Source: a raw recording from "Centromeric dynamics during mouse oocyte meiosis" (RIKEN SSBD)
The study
A collection of confocal time-lapses of mouse oocytes on SUMO, PIAS ligases, Sgo2 and PP2A at centromeres, and on centromeric cohesion.

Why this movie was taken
It is one of several recordings of oocytes expressing mEGFP-PIAS1(dn), the dominant-negative C350S form of this SUMO ligase; companion recordings show mEGFP-PIAS1. Left panel: fluorescence, a maximum projection of 10 planes 2.7 µm apart, with the fusion in green and H2B-mCherry (chromosomes) in magenta. Right panel: transmitted light, middle plane only. The field is 30 µm (0.094 µm per pixel), so only part of the oocyte may be in view. There are 105 frames, about 9.46 min apart, from 0 to 983.3 min; 7 are missing and black. The stage at the first frame is not recorded. Whole-field jumps are probably the microscope re-centring on the chromosomes. Images are smoothed, gamma 0.8, with one fixed contrast per channel, so a weak channel can show mostly background; bleaching is uncorrected. Projection hides depth. The recording was not chosen for what it shows and may be uneventful.
Question the movie was meant to answer (inferred from the record): where is the PIAS1(dn) fusion over time, and how do the chromosomes behave in an oocyte expressing it?

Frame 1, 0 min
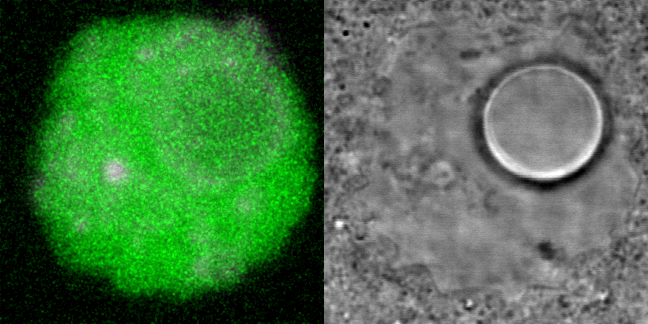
This is a fully grown mouse oocyte still in prophase I arrest, with its nucleus, the germinal vesicle, intact. The mEGFP-PIAS1(dn) fusion fills a nucleus about 25 µm across and stops sharply at its edge, so the envelope still separates it from the granular cytoplasm. In transmitted light a single round nucleolus, about 11 µm wide, sits off-centre in smooth nucleoplasm. The fusion is dimmer there, as if largely excluded; nucleoplasm above and below it in the projection probably supplies the remaining signal.

H2B-mCherry marks chromatin as one compact focus away from the nucleolus, fainter patches toward the nuclear edge and a weak nucleolar rim. Individual bivalents are not resolved, and the fusion shows no clear centromeric foci above its diffuse pool.

When arrest lifts, Cdk1 activity normally dissolves the envelope and nucleolus, bivalents condense and a spindle aligns them. Separase then cuts arm cohesin at anaphase I, while Sgo2-PP2A protects centromeric cohesin and keeps sister chromatids paired. PIAS1 helps the E2 Ubc9 attach SUMO to its targets; the C350S change in its RING-type domain should block that while leaving binding to targets possible. The experiment asks where this inactive ligase goes and whether chromosomes still behave normally.

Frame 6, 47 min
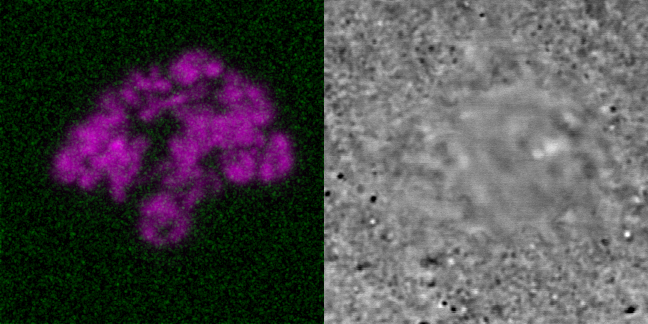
The oocyte has left prophase arrest: germinal vesicle breakdown is completed between 38 and 47 min. The envelope had already begun to yield, with a notch in one side from 9 min that deepened by 28 min; microtubule pulling is one possible cause. The fusion still filled the nucleus through 28 min, but at 38 min it dimmed there while the surrounding cytoplasm brightened, so the envelope was probably already leaking. One interval later the nuclear boundary and nucleolus were gone, leaving only a smooth patch among the granules, and the fusion had become a faint, even haze, brighter than the cytoplasm had been before. This suits escape into a cytoplasm probably some 25–30 times larger; some degradation is not excluded. No fusion stands out at chromosomes or centromeres, though weak binding could be hidden.

H2B-mCherry strengthens at the nuclear edge and nucleolar rim by 38 min, then resolves into bright, lumpy chromosomes, one forming a ring about 5 µm wide. This fits Cdk1-driven condensation, possibly with extra H2B loading. The chromosomes lie in a loose, arched group about 22 µm across, not yet aligned. The inactive ligase has therefore not blocked meiotic resumption.

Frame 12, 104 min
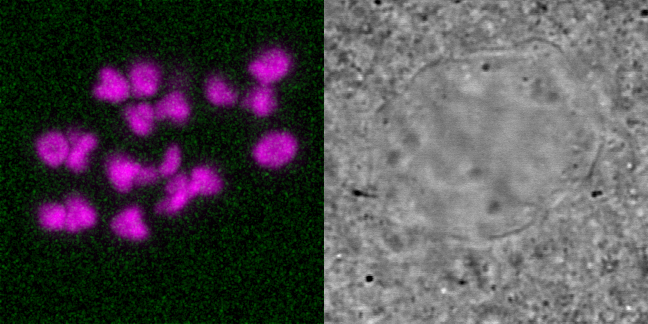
The oocyte has moved from condensation into early prometaphase. Between 47 and 66 min chromatin shortens into thicker, brighter bodies, and by 85–104 min most are separate, about 3–4 µm across and probably bivalents. I count roughly 17; a mouse oocyte should have 20, so overlap in the projection may hide some. The perinucleolar ring has broken into ordinary lumps by 57 min.

The chromosomes also disperse, their group growing from about 15 to 18 µm in its short dimension between 85 and 104 min, with an open centre most obvious at 95 min. In other mouse oocytes, a growing microtubule ball pushes bivalents to its surface before they align. That probably happens here, though tubulin is unlabelled. In support, organelles are cleared from a smooth zone that becomes about 20 µm wide by 85 min. Its thin edge is probably a shell of membranes rather than a resealed nucleus.

No plate has formed, and PIAS1(dn) remains a faint, even haze, without detectable chromosomal or centromeric foci.

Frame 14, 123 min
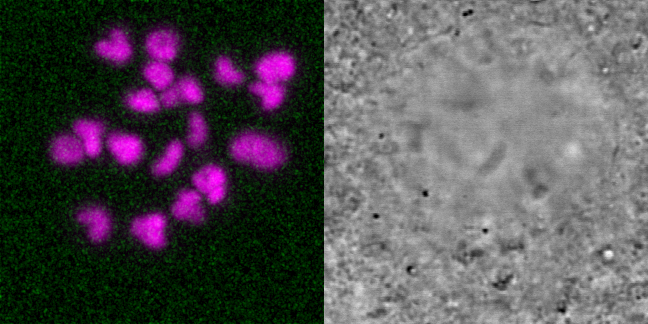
The oocyte remains in early prometaphase, with its chromosomes still dispersing and shifting individually rather than moving onto a plate. Their group becomes rounder: its short dimension grows from about 18 to 21 µm while the long one stays near 23–24 µm. Neighbours change places by a few micrometres between frames, and the lower-middle pair pulls clearly apart. This suits bivalents pushed or carried by growing microtubules, although tubulin is unlabelled. I now count about 19 bodies, and the large oval one resembles two overlapping, so all 20 bivalents are probably present.

A slender bivalent, roughly 4 by 2 µm, separates from its rounder neighbour and also shows in the transmitted-light plane. It lies well inside the group, so the bivalents may not all sit on the surface of a ball. Tension on it is possible, but orientation alone could make it look narrow.

The thin edge of the cleared zone largely fades, either as membranes disperse or as focus shifts. PIAS1(dn) remains a faint, even haze.

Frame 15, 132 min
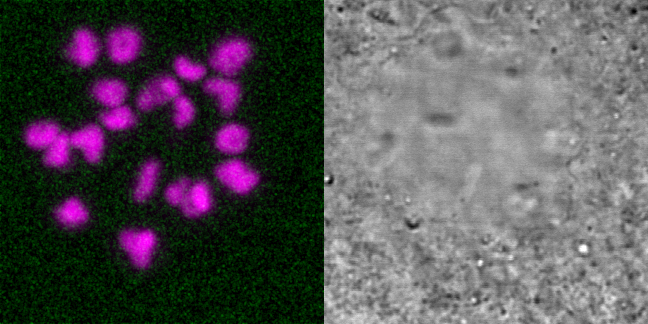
The oocyte's bivalents redistribute around an opening centre while it remains in prometaphase. After allowing for the shared field shift, the two central bivalents part: the slender one moves outward while its neighbour joins the group on the opposite side, nearly doubling their separation from about 4 to 7 µm. A chromatin-free space about 7–8 µm wide now lies between them. The whole group hardly grows, becoming nearly circular at about 22 by 23 µm, so this is rearrangement rather than further spreading. Growing microtubules probably push bivalents toward the surface of a ball or into a ring, as in other mouse oocytes; the slender bivalent's outward move weakens my earlier objection.

The large oval body resolves into two, confirming the suspected overlap. I now count about 20 bodies, matching the full bivalent set with no sign of premature homologue separation. No plate has formed, and PIAS1(dn) stays a faint, even haze.

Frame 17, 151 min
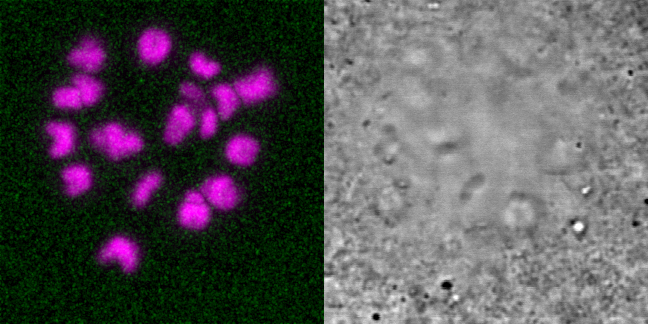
The bivalents now move largely as one set while still in prometaphase. From 132 to 151 min, those nearest the upper edge shift one way, those below the other, and the flanks follow, so the group turns by roughly 11° clockwise in the image plane. Its extent stays about 22 µm, so dispersal has at least paused. A shared microtubule scaffold could be carrying the bivalents around, but tubulin is unlabelled and rotation of the whole oocyte would look similar.

Individual movements of about 1–2 µm add to this turn. The crowded left-hand cluster loosens, with one bivalent moving up and an inner one moving out beside it, giving an arc along that flank, while two others come to overlap farther in. The central gap persists. Several bodies remain inside the outline, which fits a ball seen in projection as well as an incomplete ring.

About 20 bodies can still be accounted for, with no plate or sign of homologue separation, and PIAS1(dn) remains a faint, even haze.

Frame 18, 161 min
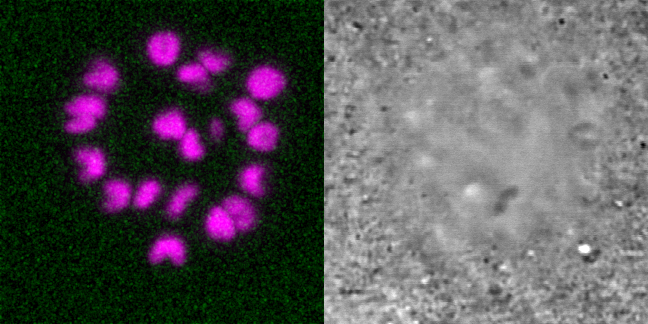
The oocyte's bivalents become a more ring-like set while it remains in prometaphase. Most now line an outline about 20–22 µm across, with only three clearly inside. One of the two overlapping bodies near the left flank has probably moved outward to fill the lower arc, though identities are uncertain across a 9-min gap. In other mouse oocytes, bivalents congress along a spherical spindle to the rim of its future equator, the "prometaphase belt", before they align [PMC12457643]; this could be one seen end-on, or still a ball in projection. The inner bodies lack sharp counterparts in the middle plane, whereas the slender one appears there, which slightly favours a ball.

After correction for the field shift, the set turns back by roughly 10–12°, opposite to 132–151 min: the left flank moves down, the lower bivalents rightward and the right flank up. A reversible swing could reflect a shifting microtubule scaffold or whole-oocyte rotation.

About 20 bodies remain; the dim inner one probably lies near the imaged volume's edge. PIAS1(dn) stays a faint, even haze.

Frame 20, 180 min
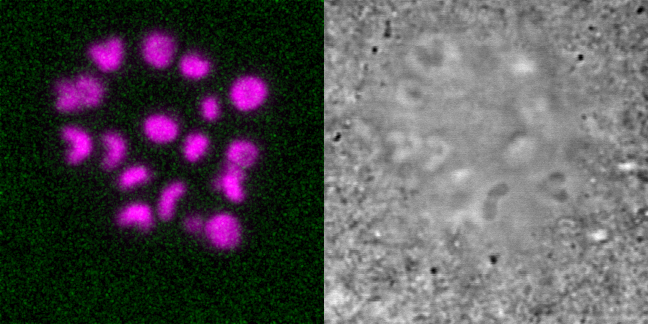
The oocyte is still in prometaphase, and its bivalents look less ring-like than at 161 min. Two from the lower-left arc move inward by about 2–4 µm, so about five now lie inside the outline instead of three. This weakens the belt reading and favours a ball, or a layer several bivalents deep. In the middle plane, the slender bivalent and one on the right flank are sharply focused while others appear as blurred, bright shapes, which also suggests that the set has depth. The formerly dim inner bivalent brightens steadily, probably as it moves farther into the imaged volume.

After allowing for the field shift, the set turns by roughly 9°, once more opposite to the last interval, so the swing continues. The outline is no longer quite round, at about 23 by 18 µm along its oblique axes.

I resolve about 18 bodies; one upper pair has merged, so overlap probably explains the shortfall. No plate has formed, and PIAS1(dn) stays a faint, even haze.

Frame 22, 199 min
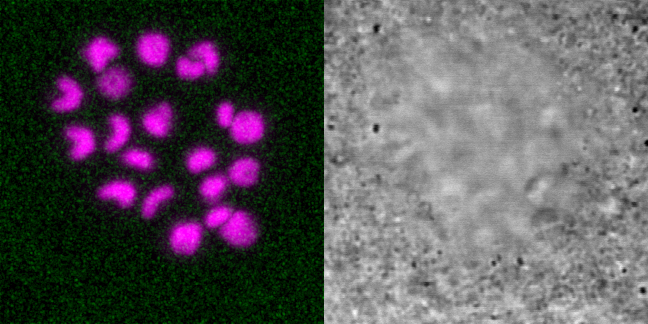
The oocyte's bivalents continue to rearrange in prometaphase, and all 20 can now be picked out singly or in touching pairs, so overlap did explain the shortfall at 180 min. The V-shaped mass on the right flank splits into two bodies whose centres lie about 2.7 µm apart, and the merged upper pair is again distinguishable. These are probably whole bivalents separating in projection, since the total argues against homologue separation.

The movement is not one rigid turn: bivalents on the right flank move down by about 2–3 µm and those at the lower left move up, while the upper ones barely shift. Different microtubule contacts, or rotation partly in depth, could do this. The slender bivalent loses its sharp middle-plane image, while two on the lower right come into focus, so depth has probably changed, although refocusing is possible.

Crescent and rounded bivalents point in different directions, giving no sign of stretching along one spindle axis. The group has become a little more oblong, about 24 by 17 µm, without a plate, and PIAS1(dn) remains a faint, even haze.

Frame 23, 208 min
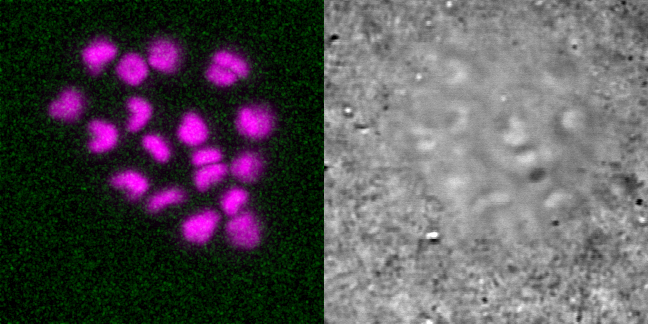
The oocyte is still in prometaphase, and its bivalents keep changing neighbours within an oblong group about 24 by 17 µm, so they are neither dispersing further nor congressing. Several upper and inner bivalents move about 2–3 µm toward the right flank, while some at the left edge and lower right barely shift. Microtubules may be carrying bivalents at different depths in different directions, but partial rotation of the set in depth would look similar.

Two bivalents deep to the right flank now lie almost parallel, about 1.8 µm apart. They are more likely neighbours brought together than separating homologues, because the total has not risen. I resolve 19 bodies; the slender one no longer stands out beside its round neighbour and is probably overlapped or has moved.

More bivalents, including inner ones, show relief in the middle plane. This further weakens the surface-only ball and suggests a filled volume or thick layer, although refocusing could contribute. No plate has formed, and PIAS1(dn) remains a faint, even haze.

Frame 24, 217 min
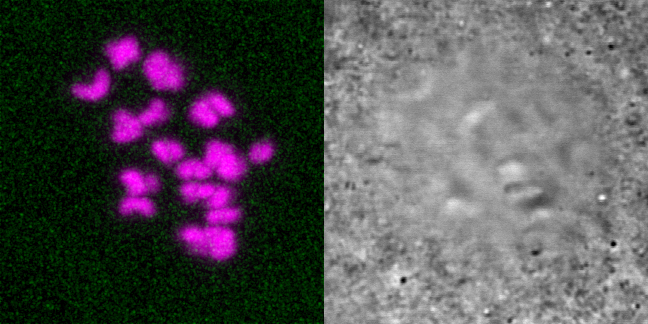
The oocyte's bivalents rearrange more in this interval than in recent ones, drawing together on one side while the cell stays in prometaphase. The oblong set narrows from about 17 to 15 µm across its short dimension but remains about 23 µm long. Bivalents near the lower right crowd into a stack, while those at the upper left stay scattered.

Several inner and lower bivalents now look like two-lobed bars lying roughly parallel, across the long dimension of the set. This could be early stretching as homologues engage opposite sides of a spindle becoming bipolar, which would weaken the 199-min picture of no shared orientation. Rotation of the set in depth could produce the same view, and tubulin is unlabelled.

I count roughly 18–21 bodies, with overlaps, so the lobes give no evidence of homologue separation. There is no plate, and PIAS1(dn) stays a faint, even haze.

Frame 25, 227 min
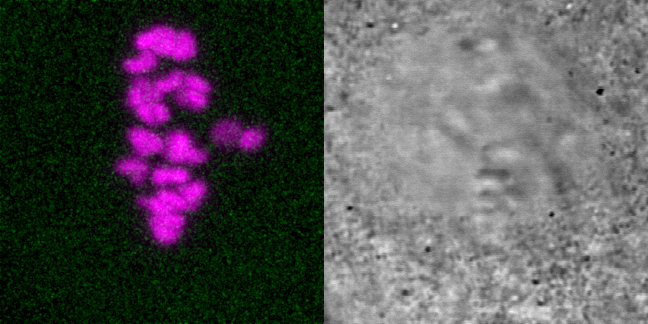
The oocyte's bivalents now converge on a shared band, the strongest sign so far of congression on a spindle becoming bipolar. The upper-left bivalents and the lower stack move toward each other sideways, leaving most of the set only about 8–9 µm wide but still about 20 µm long. The two-lobed bivalents, clearest low in the band and stacked in the middle plane, still lie across it. Because they did not turn with the outline, this supports my 217-min suggestion that homologues are being pulled toward opposite poles, and simple in-plane rotation is unlikely. A flat belt tilting edge-on could contribute; tubulin is unlabelled.

Two bivalents remain about 5–8 µm out on the right flank, probably toward one future pole. One is dim and diffuse, probably near the imaged volume's edge.

The band is too thick and loose to call a metaphase plate. Overlap prevents an exact count, homologue separation is not evident, and PIAS1(dn) stays a faint, even haze.

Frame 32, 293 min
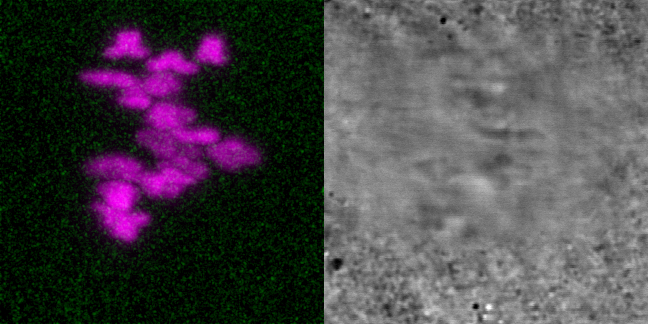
The oocyte's spindle is now probably bipolar, and its bivalents are under tension but not yet held at an equator. From 236 min on, more of them stretch along one shared axis, and several reach 5–6 µm long and under 2 µm thick. The organelle-free zone also lengthens along that axis, from about 20 µm to nearly the width of the field. Together these strengthen the 217–227 min reading over a belt seen edge-on, though tubulin is unlabelled; spindle elongation stretches bivalents toward the poles in other mouse oocytes [PMC12457643].

The set still has strays on both sides at 236 min and is narrowest at 246–255 min, once the two right-flank bivalents have rejoined it, though the band is by then tilting. It then skews further and loosens. One stretched bivalent drifts about 8 µm out on the left by 284 min and moves roughly 4 µm back by 293 min, while another moves out on the right. Unequal or corrected kinetochore attachments could drive this, as in other mouse oocytes.

Stretched bivalents still span as units, which fits intact arm cohesion; overlap prevents an exact count. PIAS1(dn) stays a faint, even haze.

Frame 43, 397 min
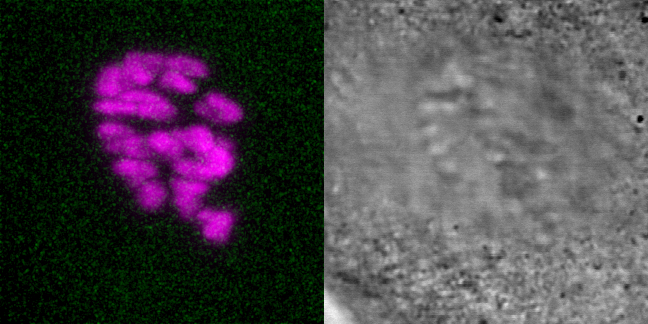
The oocyte brings most of its bivalents close to an equator but does not keep them there. After a slanted, loose arrangement at 312 min, they stack by 331 min into a band roughly 8 µm wide and 19 µm long, lying across it as stretched bars, with a pair lagging at one end. This is the nearest approach to a plate so far. By 350 min one rounded bivalent sits well off toward one future pole; it is nearer the band again by 378–388 min, when the set is about 9 µm across, but by 397 min the set has loosened to about 14 µm wide with gaps between bodies.

Unstable kinetochore attachments could explain this, as in other mouse oocytes, whether or not PIAS1(dn) contributes. Tilting in depth could add to it, since several bivalents now look shorter; however, some still span the old axis, and the middle plane shows bodies at different axial positions.

About 17–20 bodies remain distinguishable, so this is not anaphase. The oocyte's edge enters the field about 20 µm from the chromosomes, perhaps reflecting spindle migration. PIAS1(dn) stays a faint, even haze.

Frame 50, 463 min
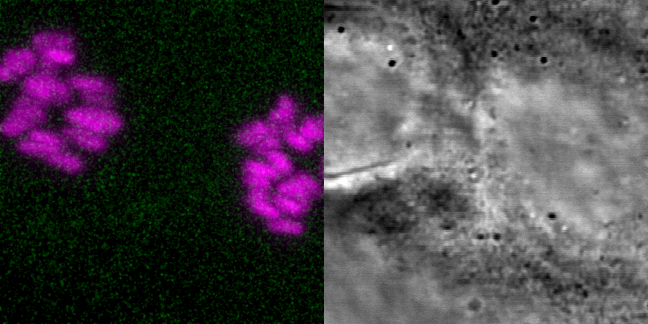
The oocyte enters anaphase I: homologues part between about 444 and 463 min, roughly 7 h after germinal vesicle breakdown. Strays drift out at 407–416 min but rejoin by 435–444 min in a compact band, with faint parallel streaks along its axis, probably spindle fibres. So the disorder at 397 min was temporary. At 454 min the band widens to about 13 µm and breaks into more, smaller bodies, probably early homologue separation. One interval later two sets lie with their centres at least 20 µm apart and about 10 µm of clear space between them, with no laggards or bridges in the gap.

This implies APC/C activation and separase cleavage of arm cohesin, so PIAS1(dn) has blocked neither. Each set is clipped by the field edge and overlapped, so equal segregation and intact sister pairing cannot be confirmed.

Organelles now fill the space between the sets, and a membrane fold reaches inward beside one set, probably the furrow forming the first polar body. PIAS1(dn) remains a faint, even haze.

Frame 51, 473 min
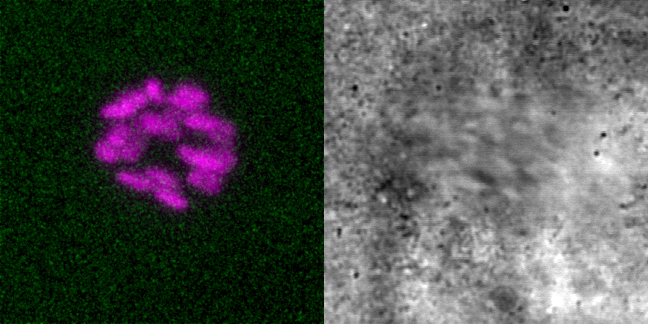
The oocyte has probably kept its homologues apart and is finishing meiosis I. One chromosome set is now wholly in the field, about 13 µm across, much like either set at 463 min, so this is unlikely to be both sets rejoined. The other is out of view, probably because the microscope re-centred. Organelle-rich cytoplasm surrounds this set and the membrane fold is absent, which favours the set kept in the oocyte over the one bound for the polar body. The chromosome pattern alone does not settle which set it is, and completion of cytokinesis is not visible.

The chromosomes form an open ring around a small gap and remain condensed, with no sign of a nucleus reforming. In mouse oocytes, Cdk1 activity is normally restored quickly, taking chromosomes directly into meiosis II. I resolve about 14–15 bodies against an expected 20 sister pairs. Overlap probably hides some, and nothing clearly shows sisters separating, but equal segregation remains unproven. The PIAS1(dn) haze is brighter than at 463 min, probably mainly because the field has moved within the oocyte, and it shows no centromeric foci.

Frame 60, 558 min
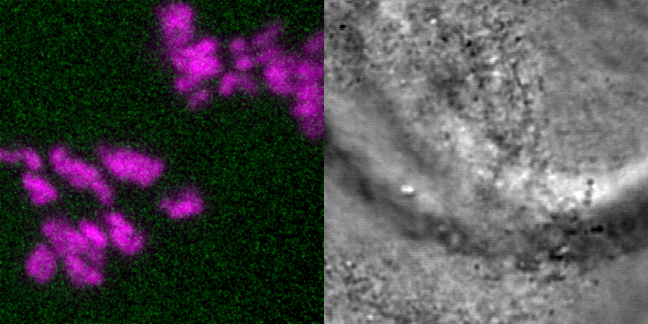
The oocyte completes the exit from meiosis I without rebuilding a nucleus, then its chromosomes loosen into a probable prometaphase II. By 492 min the visible set has compacted from about 13 to 10 µm, and it is still 10–12 µm across at 511 min. It then opens, to about 17 by 13 µm at 529 min and 23 by 15 µm at 539 min, perhaps as new spindle microtubules push it apart.

The PIAS1(dn) haze strengthens to about 529 min, from more fusion or shallower imaging, yet stays even: it does not fill a nucleus, supporting continued absence of a working envelope, and forms no foci. In a companion oocyte expressing PIAS1, foci appear on the chromosomes at this stage.

A second set enters view by 548 min, about 20 µm away, most likely the partner from anaphase I. At 558 min the lower set contains separated bars, several roughly parallel as if under tension, with one lone chromosome that has stood apart since 548 min; the upper is clumped with smaller bodies. A curved boundary now suggests oocyte and polar body side by side, but projection hides which set belongs where. The 25-µm rounded profile around the compact set at 501 min could be a polar body, so my 473-min assignment to the oocyte is insecure. Clipping and overlap prevent judging sister separation.

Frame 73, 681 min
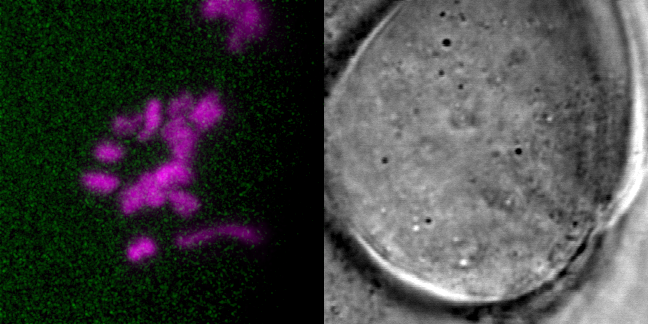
The recording now probably follows the first polar body rather than the oocyte. The set with parallel bars stays condensed and draws closer together at 567–577 min, fitting continued prometaphase II, and is out of view by 596 min; it is probably the oocyte's, but the re-centring leaves identities uncertain. A smooth, rounded cell about 28 µm wide then fills the middle plane, bordered by granular oocyte cytoplasm, and the chromosomes in view project inside it. They most likely belong to the clumped set of 558 min.

These chromosomes spread into a loose group by 624 min, then rearrange slowly into an open, irregular ring by 662–681 min, with no plate or nucleus. A short rod pokes out of the clump at 605 min and lengthens into a thread about 8 µm long, trailing from a compact body at 624–643 min; a narrow gap opens by 652 min and is plain by 662 min. Stretching, breakage or early polar-body degeneration could cause this; sister separation is not established.

PIAS1(dn) forms no foci. Its haze is strongest over the oocyte and fades to black beyond the cell's outer side, so it lies in cytoplasm, as faint fusion or autofluorescence.

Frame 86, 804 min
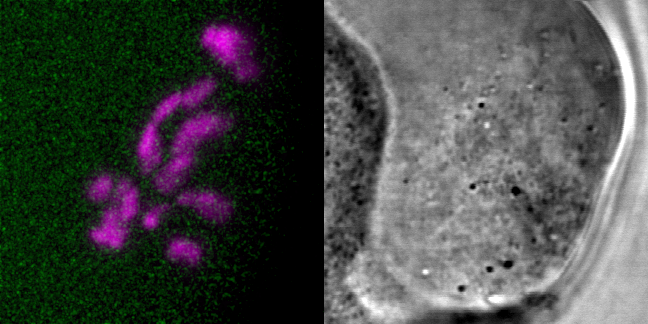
The chromosomes in the probable polar body stay condensed but lose their ring, becoming a loose scatter of strands and clumps with no plate or nucleus. They draw into a slanted band by 719 min, bunch again at 737 min, then separate from 766 min. One rod lengthens from about 8 to 11 µm and bows into an arc. Chromosomes joining end to end or stretching could explain it; disordered microtubule forces, or loss of normal structure in a failing polar body, might underlie either.

The detached thread meets another chromosome: one from the lower side of the ring comes to lie across it at 709–719 min, giving a Y shape, and the two can no longer be told apart from 756 min. By 804 min a small body and a fan-shaped piece lie there instead. These could be the two chromosomes parting again, or the thread recoiling, so sister separation remains unproven.

The smooth cell is deforming too: its side facing the granular oocyte turns concave from 747 min, perhaps pressed by the oocyte, and a small lobe begins to bulge at that contact by 804 min, though focus may contribute. The upper clump, now fully in view at about 7 µm, also projects inside this cell, but projection cannot assign it. PIAS1(dn) forms no foci.

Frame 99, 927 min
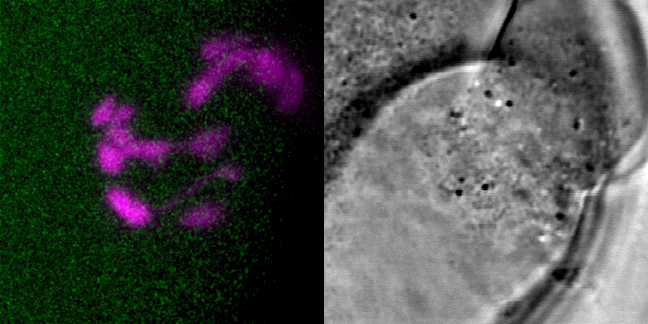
The chromosomes in the probable polar body are being pulled apart along a roughly shared axis without forming a plate or nucleus. The long arc of 804 min thins at a neck by 813 min and resolves into separate bodies by 823 min, so it was more likely chromosomes lying end to end than one stretching. By 889 min the brighter bodies collect on one side, with dimmer ones opposite and two chromatin strands reaching between; the fusion's haze fades on that dimmer side too, so depth may explain some of the difference. One strand thins to a faint link by 927 min; the other lengthens from about 6 to 8 µm as it tapers toward a bright rod. Residual microtubules pulling on entangled chromatin could do this, as could cell deformation; overlap still prevents a claim of sister separation. The upper clump opens into a bent group about 11 µm across.

The cell itself changes shape. The smooth lobe beside the granular oocyte swells through 813–823 min, and by about 860 min the concave contact has become mostly convex, while organelles lie mostly around the chromosomes. From 908 min a sharp cleft in the contact marks off a darker lobe on the side where the upper group projects. Cortical contraction, an abortive division, cell rotation or a focus change could contribute. PIAS1(dn) forms no foci.

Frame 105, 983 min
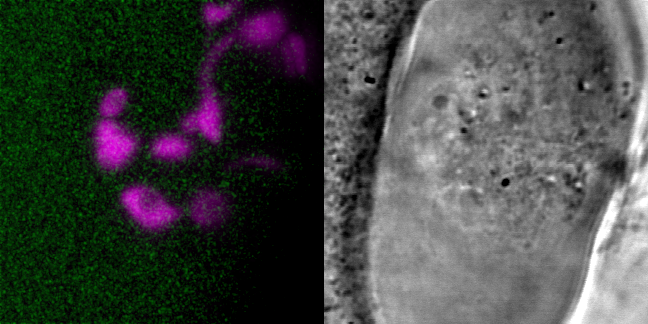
The chromosomes in the probable polar body lose some connections and gain others, gathering into fewer, rounder masses without a plate or nucleus. The faint link to the lower bright rod fades out by 945 min, leaving a stub that shortens into the rod. This fits a stretched strand breaking and recoiling, though the small body at its other end draws into a dim streak about 5 µm long. The horizontal bridge also parts, and its dim outer body meets the descending tip of the upper group by 955–964 min. The two form a triangular mass, joined to the upper group by a thinning neck. If that neck is continuous rather than overlap, the upper group shares this cell.

The contact with the oocyte loses its cleft and straightens, so no lasting division of this cell is seen. Rounding chromatin could mean decondensation or degeneration, but PIAS1(dn) does not accumulate in it, giving no evidence of functional nuclei. Its haze over the neighbouring oocyte is brighter now than when this cell came into view, so some fusion probably persists or is still made, although depth could contribute. The recording ends with homologue separation visible, PIAS1(dn) never detectably centromeric, and the oocyte's meiosis II and sister cohesion unresolved.

